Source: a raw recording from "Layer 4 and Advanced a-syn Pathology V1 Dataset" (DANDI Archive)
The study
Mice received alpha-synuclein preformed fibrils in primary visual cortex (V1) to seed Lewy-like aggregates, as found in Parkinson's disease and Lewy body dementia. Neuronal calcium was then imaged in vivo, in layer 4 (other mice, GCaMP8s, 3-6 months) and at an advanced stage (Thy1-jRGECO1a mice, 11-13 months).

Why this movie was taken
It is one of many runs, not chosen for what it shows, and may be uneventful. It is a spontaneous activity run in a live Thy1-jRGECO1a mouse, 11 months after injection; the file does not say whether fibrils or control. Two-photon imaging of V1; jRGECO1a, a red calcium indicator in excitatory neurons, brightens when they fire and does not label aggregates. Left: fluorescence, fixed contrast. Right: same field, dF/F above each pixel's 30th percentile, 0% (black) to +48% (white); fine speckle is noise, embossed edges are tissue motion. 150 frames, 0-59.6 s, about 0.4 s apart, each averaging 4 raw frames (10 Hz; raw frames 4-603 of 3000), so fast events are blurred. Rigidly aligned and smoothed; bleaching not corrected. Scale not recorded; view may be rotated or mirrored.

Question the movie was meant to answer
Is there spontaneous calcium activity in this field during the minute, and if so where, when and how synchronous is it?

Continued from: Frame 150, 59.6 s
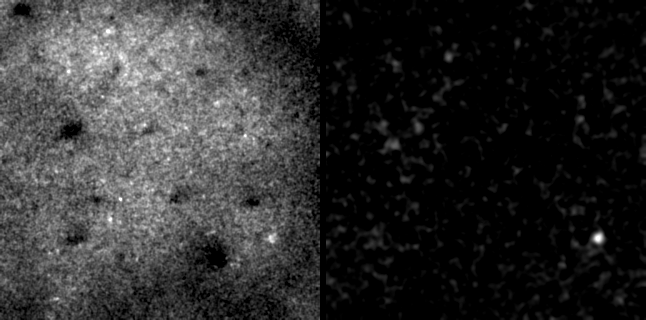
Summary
Excitatory neurons in visual cortex fire sparsely here. Spikes admit calcium, jRGECO1a brightens, and pumps and buffers then restore baseline. Most signals come from small compact profiles, probably dendrites cut in cross-section, within a neuropil haze.

The clearest activity is in steady tissue, from about 16 to 48 s. A process below centre, already up at 6.0 s, rises again at 16.4-18.0, 30.0 and 35.6 s. An upper process beside a small vessel peaks at 43.2 s and again at 56.4-58.0 s. Others take turns, many rising only once.

Near silence, as at 32.8, 38.8-41.2, 48.0 and 57.6 s, alternates with broader neuropil rises. Those at 26.8 s (about 5%) and 42.8 s (about 6%) come without a detectable change in the texture of inactive tissue.

Twice, at about 9-14 and 48-56 s, the tissue moves to the same second depth and back. Nearly every compact structure bright in the first of these periods is bright in the second, and few of them at other times. The central process belongs to this set, so its long plateaus mainly show focus, not sustained calcium. Neuropil also rises within these periods, by about 7% at 10.8 s and 13% at 53.6 s, and falls again while the tissue is still displaced, so it probably carries real activity. The fading background may partly reflect uncorrected bleaching.

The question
The movie answers in part. Spontaneous calcium activity is present, in scattered small processes at different times. The best evidence is the process below centre, rising repeatedly at one position in steady tissue, and the upper process at 56.4-58.0 s, which rises and falls while neuropil is at its lowest.

Most activity is asynchronous. At 42.8 s, however, about twenty compact sites are up at once, modestly more than their separate timings would give by chance, with neuropil raised evenly across the field; this is partial synchrony. The rise at 26.8-27.2 s is similar but weaker, and its number of sites is not clearly above chance. During 48-56 s, synchrony of the compact sites cannot be judged. Nor can firing rates or any synuclein effect.

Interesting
1. The largest neuropil rise, at 53.2-53.6 s, falls within a change of depth. Locomotion moves visual cortex axially by microns in other mice (PMC7318612), so one bout of movement or arousal may both excite the cortex and shift it. The coincidence is clear; the cause is a guess. Recording running, pupil and whisking, with a calcium-insensitive second label to track depth, could test it.

2. The process below centre rises four times, at roughly 6, 17, 30 and 35 s, for one to two seconds each. As indicator decay is fast in this mouse line (PMC6181368), each rise suggests continued spiking. I am fairly sure the activity is real, but unsure whether it is one neuron's bursting. Full-rate imaging with tracing to its soma would tell.

3. Many fine bright points persist through the steady period without a clear dF/F signal. jRGECO1a accumulates in lysosomes in these lines (PMC6181368), and lipofuscin is expected in old neurons; silent processes are the third option. Confidence in their persistence is good, in their identity low. Spectral or lifetime imaging, then histology of the same site, would distinguish these.

